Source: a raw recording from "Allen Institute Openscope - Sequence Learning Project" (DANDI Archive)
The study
Head-fixed mice on a running wheel passively watch three 2 s natural movie clips (A, B, C) while a multi-plane two-photon microscope images four visual cortical areas at two depths each. Random-order sessions come before and after training sessions in the fixed order A-B-C. The project asks whether cortical neurons come to predict a learned sequence, and whether this is common to several areas.

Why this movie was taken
It is one recording of many, not chosen for what it shows. Mouse 688425 (female, 145 days, Cux2-CreERT2;Camk2a-tTA;Ai93) is in a training session with no earlier one on record, 36 min in, repeats 357-367 of 500. The plane is posteromedial visual cortex (PM), 175 um deep. GCaMP6f in upper-layer excitatory neurons brightens when a cell fires. Left: fluorescence, fixed contrast. Right: dF/F against each pixel's median in this clip, black 0% to white +52%, so decreases are not visible; flickering speckle is noise. 142 frames, 0 to 59.32 s, each averaging 4 raw frames (about 0.4 s); 1.21 um per pixel. Clips run back to back without grey: A starts at 0.8 s and every 6 s after, B at 2.8 s, C at 4.8 s. Recorded running speed is 0 throughout. Motion-corrected by the authors; smoothed; no bleaching correction.

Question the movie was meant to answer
Which cells in this field change in fluorescence, when, and is there any relation to the clips?

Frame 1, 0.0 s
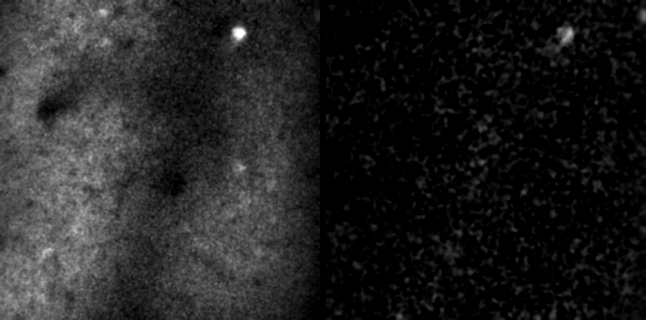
The system is a patch of layer 2/3 in PM, a higher visual area, where excitatory neurons receive input from primary visual cortex along with local and feedback signals. When one of these neurons spikes, calcium enters through voltage-gated channels and binds GCaMP6f, which brightens within tens to hundreds of milliseconds and fades over several hundred more. Each 0.4 s frame therefore reports bursts of firing rather than single spikes. The mouse is still and has already seen A-B-C more than 350 times this session, so a cell tied to the sequence should brighten at the same phase of the 6 s cycle, repeat after repeat.

Clip C is now in its second half, and the population is mostly quiet. One bright soma beside the broad dark band is above its own median, with a weaker rise at the field's edge near it. The soma's strong raw signal could reflect high indicator expression or sustained firing; its dF/F suggests it has fired recently. Elsewhere diffuse neuropil, the mesh of labelled dendrites and axons, dominates, and few somata stand out. The dark band and patches are probably shadows or cross-sections of blood vessels. One frame cannot link this activity to clip C.

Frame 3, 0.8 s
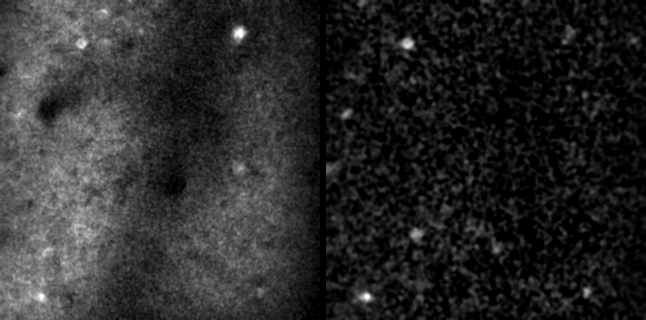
A scattered group of neurons fires almost together as clip C gives way to clip A. One small cell, on the same side of the dark band as the bright soma, brightens in the last part of clip C and is back near baseline a frame later, as expected of GCaMP6f after a brief burst. At 0.8 s a different set rises from near baseline within one frame: two strong somata, one near the upper dark patch and one near the field's lower edge, plus several weaker spots. Meanwhile the bright soma fades toward its median while staying bright in raw signal, so high baseline fluorescence explains most of its brightness.

Background fluorescence lifts by about 3%, which would fit shared input reaching the area. The abrupt scene change could drive these cells, but so could C's last images. In a random-order recording of this field three days earlier, the cell by the upper dark patch fired at the end of six of eight C clips whichever clip came next, so for that cell late-C images are the better guess than A's onset or anticipation. The test here is whether the same cells return near 6.8 s.

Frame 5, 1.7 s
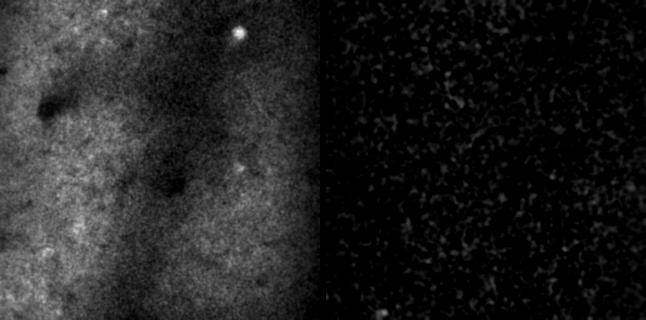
The ensemble that fired around the start of clip A falls silent quickly, and activity passes briefly to other cells. By 1.3 s both strong somata from the transition are back near baseline, so their firing was probably short and not sustained by A's continuing images. A different neuron now brightens sharply, roughly one or two cell widths from a weaker spot active at 0.8 s, and returns to near baseline by 1.7 s. The small cell near the lower far edge stays up through 1.3 s, while one near the upper far edge becomes clearer. These staggered peaks could reflect tuning to successive images within A, or unrelated spontaneous bursts.

At 1.7 s almost every cell is near or below its median, apart from one new weak spot at the lower edge. Background dF/F has also dropped across the field, which fits a fall in shared neuropil activity, though a small focus shift could do the same.

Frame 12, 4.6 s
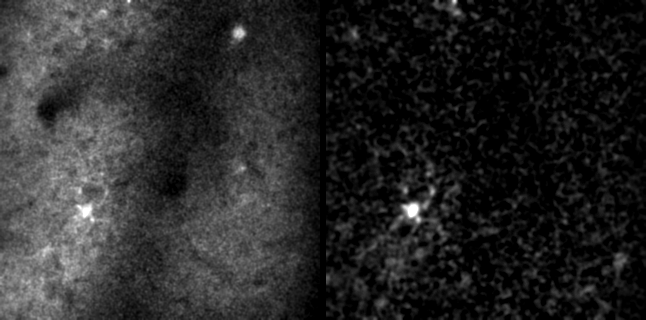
Layer 2/3 stays sparse through most of clip B, then one neuron fires a strong burst around the switch to C. Weak, single-frame rises appear in a few cells late in A, the clearest beside the upper dark patch at 2.5 s, and the field is again almost silent at 3.4 s. At 3.8 s, 1.0 s into B, two cells on opposite sides of the dark band rise weakly together. Background fluorescence lifts at 3.8 and 4.2 s, which fits returning neuropil activity, though a slight focus change could add to it.

By 4.6 s a soma that was near its median one frame earlier exceeds the +52% display limit, and thin processes beside it brighten too. These are probably its proximal dendrites, loaded with calcium by back-propagating spikes. The hazier rise next to it could be out-of-plane dendrites or active neighbours. A cell at the upper edge also rises.

The persistently bright soma also starts to climb in raw signal, from its lowest level at 3.8 s, before C begins at 4.8 s. It is still below its clip median, so dF/F does not show it. Late-B images or anticipation could start it. A return of the strong late-B neuron near 10.6 s would favour a link to the sequence over a spontaneous burst.

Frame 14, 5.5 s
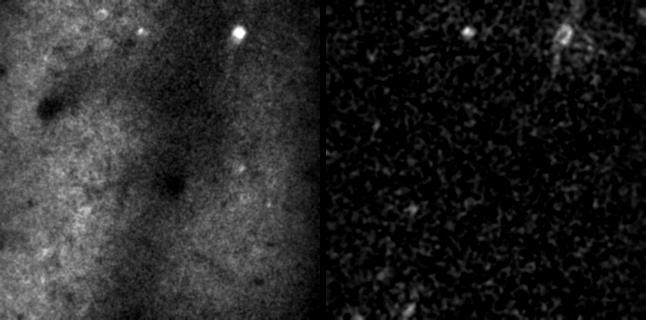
As clip C begins, firing passes from the late-B neuron to other cells, and that neuron's calcium clears. Its processes are already near baseline at 5.0 s, while the soma fades and is only faint by 5.5 s. This fits one brief burst, with thin dendrites probably clearing calcium faster than the soma. At 5.0 s a cell beside the dark band, near the upper edge, rises and stays up through 5.5 s, suggesting continued firing into C. A faint cell at the lower far edge also rises at 4.6-5.0 s; it lies well away from the small lower cell that was active around A's onset, so it is a different neuron.

By 5.5 s the persistently bright soma's climb, begun late in B, has taken it above its median, and a process leaving it brightens too, arguing for true activity. Its dF/F ring suggests calcium rising in cytoplasm around a centre with high baseline, from a labelled nucleus or from light above and below the cell. This soma was also raised at 0 s, about 0.5 s later in C's phase: a first hint of recurrence, not yet proof.

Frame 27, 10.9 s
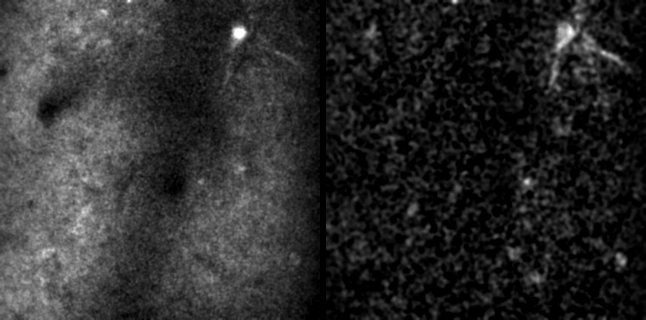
The test set at 4.6 s is met: the late-B neuron fires again at 10.5 s, 1.7 s into B and in the same place, with processes lit around it. Another repeat comes at 6.7 s, when the cell above the upper dark patch fires from late C into A, as it did at 0.8 s, so it did not wait for A's onset. The small cell near the lower far edge likewise returns early in A (7.2 s).

As clip C returns, the persistently bright soma beside the dark band fires strongly again, after dimming in raw signal through clips A and B. At 10.9 s its dF/F rises with a process leaving it, probably a dendrite carrying back-propagated calcium. A second oblique process lights up too. Earlier I credited most of this soma's brightness to baseline; its dimming shows that recent firing contributes as well. It has now been raised in three successive C clips but at different phases. Background also rises, so a focus shift could add to the processes.

In between, firing stays sparse: two distant cells fire late in A (8.4 s), and in B one cell rises weakly about 1 s in (9.7 s), at the place and phase of one of the 3.8 s pair.

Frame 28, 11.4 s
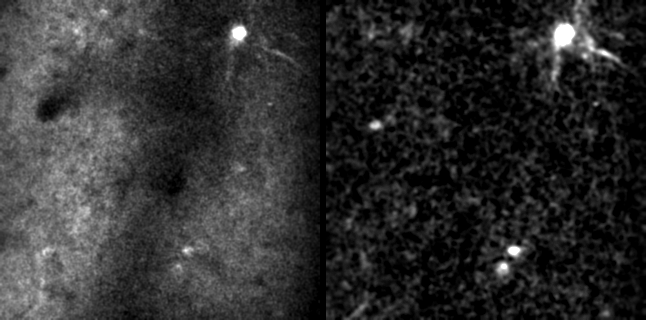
The persistently bright soma builds to a much stronger response early in clip C, probably because its firing continues. Its dF/F now exceeds the display limit across the whole cell body, where at 10.9 s only a dimmer, lopsided wedge was raised, while its descending process gains little. This fits calcium rising first in a thin dendrite and accumulating later in the larger soma, although a small shift could have shaped that wedge. The phase, about 0.6 s into C, nearly matches its 5.5 s response. That strengthens the link to C, but two well-matched repeats remain weak evidence. The oblique process stays bright and can be followed almost to the soma, so it is probably a dendrite of the same neuron.

Other cells join: two neighbours beside the lower dark band rise sharply, the upper from only a faint haze, along with one near the upper dark patch. The small mid-field cell active at 10.9 s is quiet again. Background fluorescence is also at its highest so far, nearly 5% above its median, which fits neuropil driven by a shared input to the area. The cells still stand out well above it, so they fire on their own account, perhaps as part of that shared response.

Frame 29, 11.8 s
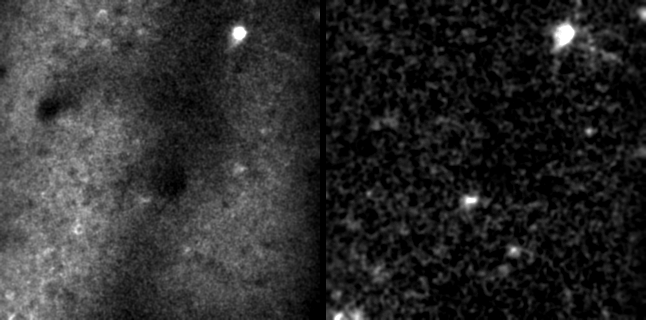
Midway through clip C, activity passes to new cells while the persistently bright soma beside the dark band holds its calcium. Its dF/F still exceeds the display limit, so the cell has probably kept firing, although slow clearance from a large soma could contribute and saturation hides any modest decline. Its descending and oblique processes both fade close to background, which fits faster clearance from thin dendrites. Fine detail elsewhere in the raw image also changes, so a slight focus shift could have taken them out of plane.

This soma was also raised about 1.2 s into C at 0 s, so the differing phases noted earlier may be parts of one prolonged response.

The lower of the two neighbours decays nearly to baseline and the upper more slowly, as after brief bursts. Three cells now rise within a frame: one beside the lower dark patch, one at a lower corner, and one at the field's edge beyond the bright soma. All three were up in the same places at 5.9 s, also about 1.0 s into C, and the edge cell at 0 s as well. A set of neurons therefore seems to follow C's middle images; the repeat near 17.8 s will show how reliably.

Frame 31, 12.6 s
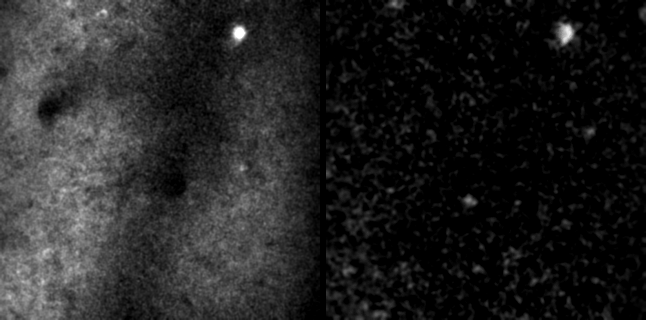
The ensemble active in clip C winds down before or around the switch to A at 12.8 s. The persistently bright soma still exceeds the dF/F display limit at 12.2 s but is clearly below it, though still raised, at 12.6 s, so its firing has probably slowed or stopped and calcium is being cleared. It also faded near the end of C at the start of the movie, which favours a response centred on C, though still on few repeats.

The cell beside the lower dark patch stays strong through 12.2 s, suggesting its burst continued, then drops within one frame. The cell at the edge beyond the bright soma follows the same course. A small spot farther from the dark band flashes only at 12.2 s, and the lower-corner cells have already faded by then.

Background dF/F falls too, so reduced neuropil activity or a small focus shift could exaggerate the decline. Neither strong soma from 0.8 s is up yet. The one above the upper dark patch fired in late C one cycle ago, so it is absent at that phase here.

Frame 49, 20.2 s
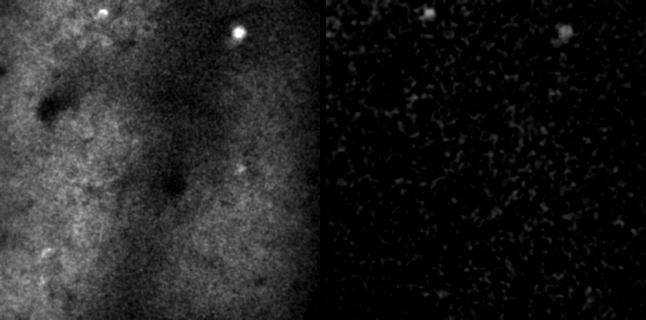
Through this cycle several cells fire at the phase where they fired before. A lower-corner cell bursts just after A begins at 13.0 s and again at 18.9 s, strongly both times. In B, the two cells on opposite sides of the dark band rise together at 16.0 s, 1.2 s into the clip, more strongly than at 3.8 s. The small cell near the lower far edge returns early in both A clips (13.5 and 19.4 s), and the cell beside the lower dark patch weakly at 17.7 s, near its predicted phase.

The persistently bright soma responds again, spilling over both ends of C. It is dim and near its median early in B (15.1 s), and at 16.4 s it jumps, with nearby processes, before C's first images could have driven it. By 16.8 s it is close to the display limit, and exceeds it by 17.7 s. It is still clearly raised just after A begins (18.9 s) and faintly so at 20.2 s. Late-B images, anticipation or a spontaneous start could explain the early rise, and residual calcium or continued firing the tail.

Other strong bursts, below the upper dark patch in A (13.9 s) and at the near edge in C (17.7 s), have no earlier match, so their link to the clips remains open.

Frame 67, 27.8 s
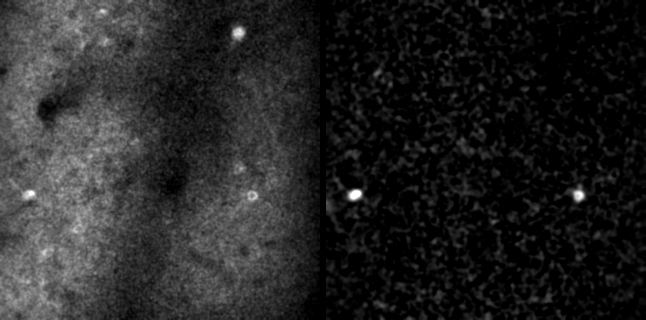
Two neurons on opposite sides of the dark band fire together in clip B for the third cycle running. After 16.0 s, they were up at 21.5 s, about 0.7 s into B, and are strong again at 27.8 s, about 1.0 s into B. One appears as a ring, as expected when GCaMP6f fills cytoplasm but is largely excluded from the nucleus. Weak rises at 3.8 s, and at 9.7 s in the ring cell alone, fall at the same phase, so the response varies in strength more than in timing. B's images are the likely drive: in a random-order recording of this field three days earlier, the ring cell fired about 1 s into all four B clips whatever came before, and once in A.

The small cell below the lower dark patch repeats its C response at 23.1 s, and the late-B neuron's neighbour fires as A begins (24.8 s), as at 0.8 and 18.9 s.

The persistently bright soma repeats its own cycle. It starts to rise at 22.3 s, in late B, exceeds the display limit with branching processes at 22.7 s, around C's onset, holds at 24.0 s after the processes fade, then declines through A to near or below its median. The oblique process visibly converges on this soma, so it is probably its dendrite.

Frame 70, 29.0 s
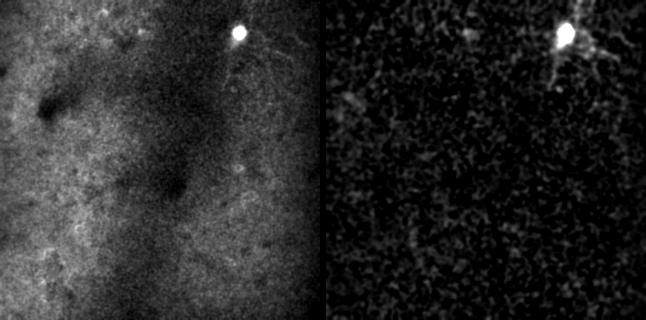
The persistently bright soma beside the dark band starts its next burst as B gives way to C, while the pair active in B shuts down. In raw signal it begins to lift at 28.2 s; it is modestly raised at 28.6 s and beyond the display limit at 29.0 s, about 0.2 s into C. Processes leaving it on several sides light up too, even in raw signal, as expected if strong firing sends spikes back into its dendrites and opens calcium channels there. The oblique process again converges on the soma, supporting that it is its dendrite. This fifth consecutive rise around the B-to-C switch makes chance unlikely. It repeats the late-B start seen at 4.2, 16.4 and 22.3 s, so C's first images can add to the burst but probably do not begin it; late-B images or anticipation could.

The B pair separates as it declines: the ring cell dims by 28.2 s while its partner across the dark band stays strong, probably firing slightly longer, and both are near baseline by 29.0 s. Two weaker lower cells rise late in B, in about the same places as at 10.5 s, and have faded by then.

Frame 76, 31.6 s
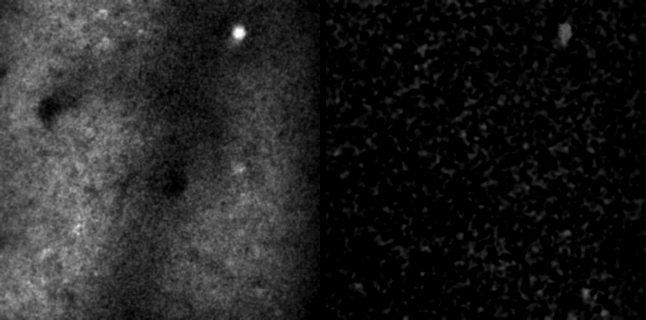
The persistently bright neuron's burst winds down through clip C and into A, much more slowly than the brief bursts around it. Its soma stays beyond the display limit through 29.9 s, although its dendrites weaken at 29.4 s and are lost in the noise half a second later. It then dims in steps from 30.3 s and is only faintly raised at 31.6 s, about 0.8 s into A. GCaMP6f usually clears faster, with half-decay near 0.14-0.35 s in other mouse cortex (PMC4177405), so firing probably tapered through C, though heavy calcium loading could also prolong the decay. The gradual fall spans A's onset at 30.8 s, so the switch itself need not end the response.

Other neurons fire briefly and in turn, each at its earlier phase. The small cell below the lower dark patch fires at 29.4 s, 0.6 s into C, as at 11.4 and 23.1 s. The late-B neuron's ring-shaped neighbour fires at 30.7 s, fading by 31.1 s, close to its A-onset times of 0.8, 18.9 and 24.8 s. Two lower-edge cells peak at 31.1 s, just after A begins, both in the places of earlier A-onset cells. The soma above the upper dark patch shows only a weak rise, so the 0.8 s ensemble is recruited in part.

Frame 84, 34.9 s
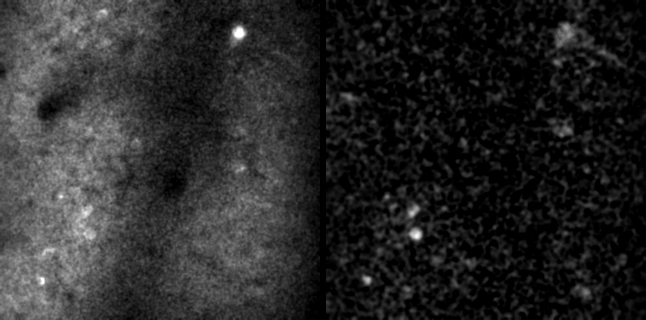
Layer 2/3 goes from near silence at the start of clip B to a local burst late in the clip, just before the persistently bright neuron begins its next response. Little fires at 32.8 s. At 33.7 s, 0.9 s into B, the earlier B pair rises again in the same two places on opposite sides of the dark band, but more weakly.

By 34.5 s a lower-corner cell exceeds the display limit and a soma near the band brightens with oblique processes, probably its dendrites carrying back-propagated calcium. The soma is the late-B neuron of 4.6 and 10.5 s, and the corner cell also fired late in B at 10.5 and 28.6 s. At 34.9 s both fade while the soma's immediate neighbour fires. These staggered bursts fit cells tuned to successive images rather than one synchronous drive, though the neighbour is out of place here, since it has usually fired around A's onset.

The persistently bright soma, not raised at 34.5 s, rises clearly in raw signal at 34.9 s with a process leaving it. This extends its recurrence around the B-to-C switch. C begins at 34.8 s, so this cycle shows no clear early rise like that at 16.4 s. A slightly raised background also adds uncertainty.

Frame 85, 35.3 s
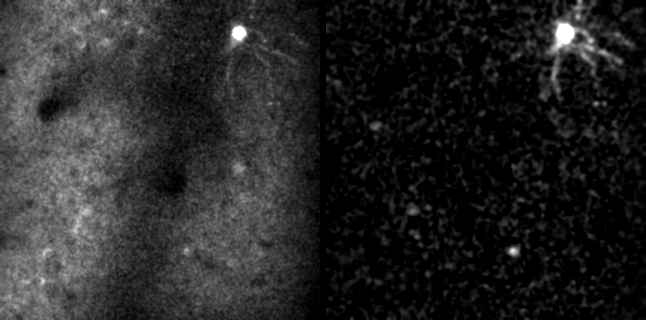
The persistently bright neuron beside the dark band completes a strong burst about 0.5 s into clip C. Its soma goes from modestly raised to beyond the display limit in dF/F, and several branches radiating from it light up even in raw signal. They are probably its proximal dendrites, filled with calcium as spikes propagate back, though local synaptic input could contribute. Background does not rise with them, so a focus shift alone is an unlikely explanation.

This is the sixth consecutive cycle with activity near the B-to-C switch. In raw signal the rise splits about evenly between 34.9 s and this frame. Its first half therefore came too close to C's onset at 34.8 s to tell late-B or anticipatory input from C's first images, while the second half fits drive by C.

The late-B burst meanwhile ends: the lower-corner cell is back near baseline and the last-firing neighbour nearly so. The small cell below the lower dark patch fires again 0.5 s into C, its fourth strong response at this phase after 11.4, 23.1 and 29.4 s, with a weak one at 17.2 s. That makes C's early images its likely drive.

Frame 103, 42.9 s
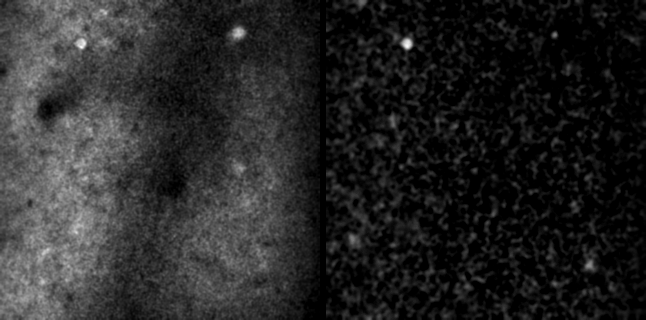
The persistently bright neuron beside the dark band breaks its run: no clear burst appears in the next clip C. Its last response faded slowly, with dendrites lost by 36.6 s, the soma still raised 1.1 s into A (37.9 s), and only a faint trace early in B. At 40.4 s it is near or below its median, and it remains so through the following C clip, apart from a change close to the noise at 41.2 s. The soma stays in view and background is not depressed, so focus loss is unlikely. Its link to C is therefore probabilistic, perhaps varying with arousal, gaze or adaptation.

Other cells still follow the clips. The small cell below the lower dark patch rises weakly 0.4 s into C (41.2 s), and the edge cell beyond the bright soma fires at 42.1 s, as it has in the middle of every C clip. In A, the small cell near the lower far edge is active (37.0-38.3 s), and late in A a far-edge cell peaks at 38.7 s in the place and near the phase of 8.4 s. At 42.9 s the neuron above the upper dark patch, one of the 0.8 s ensemble, fires strongly again around the switch to A, after several cycles with little response.

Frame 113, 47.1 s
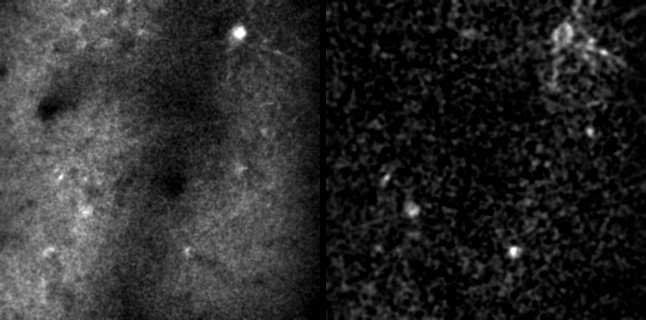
The persistently bright neuron beside the dark band recovers its response after one skipped cycle. Its soma had sunk to its lowest raw level so far by about 46 s, in B. At 46.7 s it lifts slightly as the oblique dendrite appears, and by 47.1 s, 0.3 s into C, it has brightened by about three quarters over that level, with several radiating dendrites, probably through back-propagating spikes. Measured against the clip median this looks like a thin rim below the display limit, because the soma started so low; the raw jump is as large as in several earlier bursts. The previous miss therefore looks like trial-to-trial variability rather than lasting loss of responsiveness. The start around the switch again leaves late-B or anticipatory input possible, with C's first images adding to it.

Other neurons return on schedule. The late-B neuron fires strongly at 46.7 s, its phase at 4.6, 10.5 and 34.5 s, and the small cell below the lower dark patch joins at 47.1 s. Two other spots rise with it, though a slight background rise adds uncertainty. Before that, the two cells that fired late in A at 8.4 s fire together again at 44.6 s, and in B the ring cell of the B pair rises weakly at 45.9 s, without its partner.

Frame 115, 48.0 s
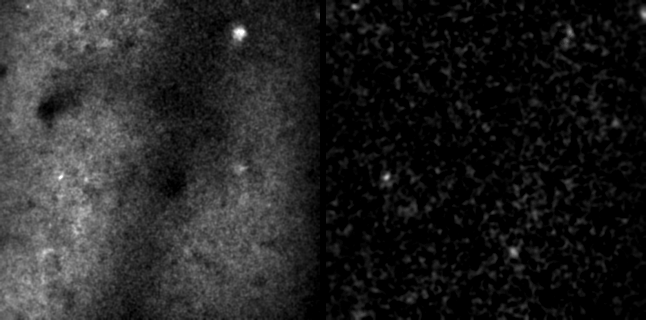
The persistently bright neuron's burst is already fading while other cells are still firing. Most dendritic signal is gone by 47.5 s, but the soma itself declines slowly: at 48.0 s, about 1.2 s into C, its raw signal above the surrounding tissue is still roughly twice what it was before the burst. Because this burst started from a low level, its tail falls near the clip median and almost vanishes from dF/F. Unlike the 11.4 and 29.0 s bursts, it does not hold a plateau through C, so the neuron probably stopped firing sooner. Its response to C thus varies in duration.

Its partners follow separate time courses. A small cell beyond the dark band peaks at 47.5 s, as the larger late-B neuron below it fades; the small cell below the lower dark patch stays strong until then, and both small cells persist weakly at 48.0 s. The edge cell beyond the bright soma newly brightens, 1.2 s into C, as at 5.9, 11.8, 36.2 and 42.1 s. The sequence from the small cell at about 0.5 s to the edge cell at about 1.2 s has now repeated over several C clips, so successive C images probably recruit them in turn, while the cell beyond the band has no earlier match.

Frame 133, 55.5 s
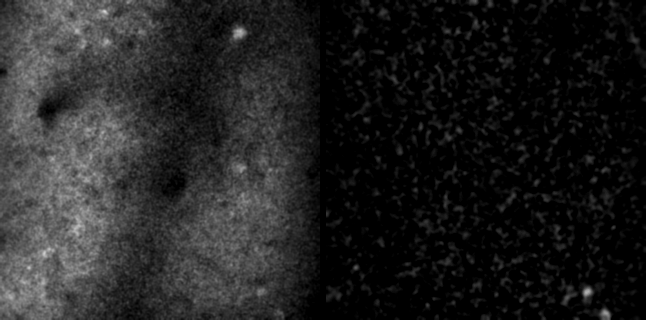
The population keeps following the clips while the persistently bright neuron gives only a modest response to C. Its signal lifts at 53.0 s and rises further at 53.4 s, 0.6 s into C, to about a third above its level before the clip, with a faint process leaving it, then fades through 53.9 and 54.3 s. It remains near or below the clip median, so dF/F barely shows it. This is a small burst rather than a miss; adaptation or a change in arousal could have weakened it.

Other cells repeat more clearly. The cell above the upper dark patch fires at 48.8 s and again at 54.7 s, around the switch to A. The small cell near the lower far edge is up at 49.2 s and strongly at 55.1-55.5 s, early in A, as in most earlier A clips, and is joined the second time by a neighbour. In B, the pair returns in its fixed places, one cell leading at 51.3 s and the ring cell beyond the display limit at 51.7 s, though background rises too. In C, the small cell below the lower dark patch fires at 53.4 s, then the edge cell beyond the bright soma and a lower-corner cell at 53.9 s. Late A (50.5 s) is nearly silent.

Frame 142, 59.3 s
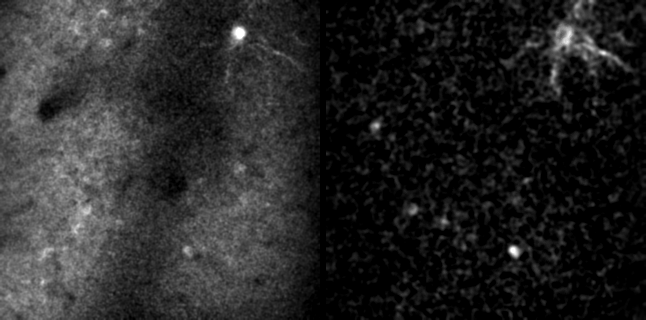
The persistently bright neuron beside the dark band fires strongly again about 0.5 s into clip C. Its soma begins to lift in raw signal at 58.9 s, around the switch, but most of the rise comes in the next frame. Its rim and several radiating dendrites brighten, some even in raw signal, probably carrying back-propagated calcium. The soma gains about 80% over its level late in B, from a low start, so its dF/F understates the burst. A lasting decline is therefore unlikely; variable responsiveness fits better. Overall it rose around nine of ten C onsets, missing only the one at 40.8 s and responding modestly at 53.4 s, and in several of them it started before C.

The small cell below the lower dark patch also fires, at the phase of its earlier C responses. The late-B neuron was up again at 58.5-58.9 s and is fading, and two others rise around the switch and fade by 59.3 s. Before that, the late-A cell at the far edge fired at 56.8 s and one of the B pair weakly at 57.6 s. Each clip thus recruits a recognisable set. The fixed order here cannot by itself separate C's images from learned prediction.

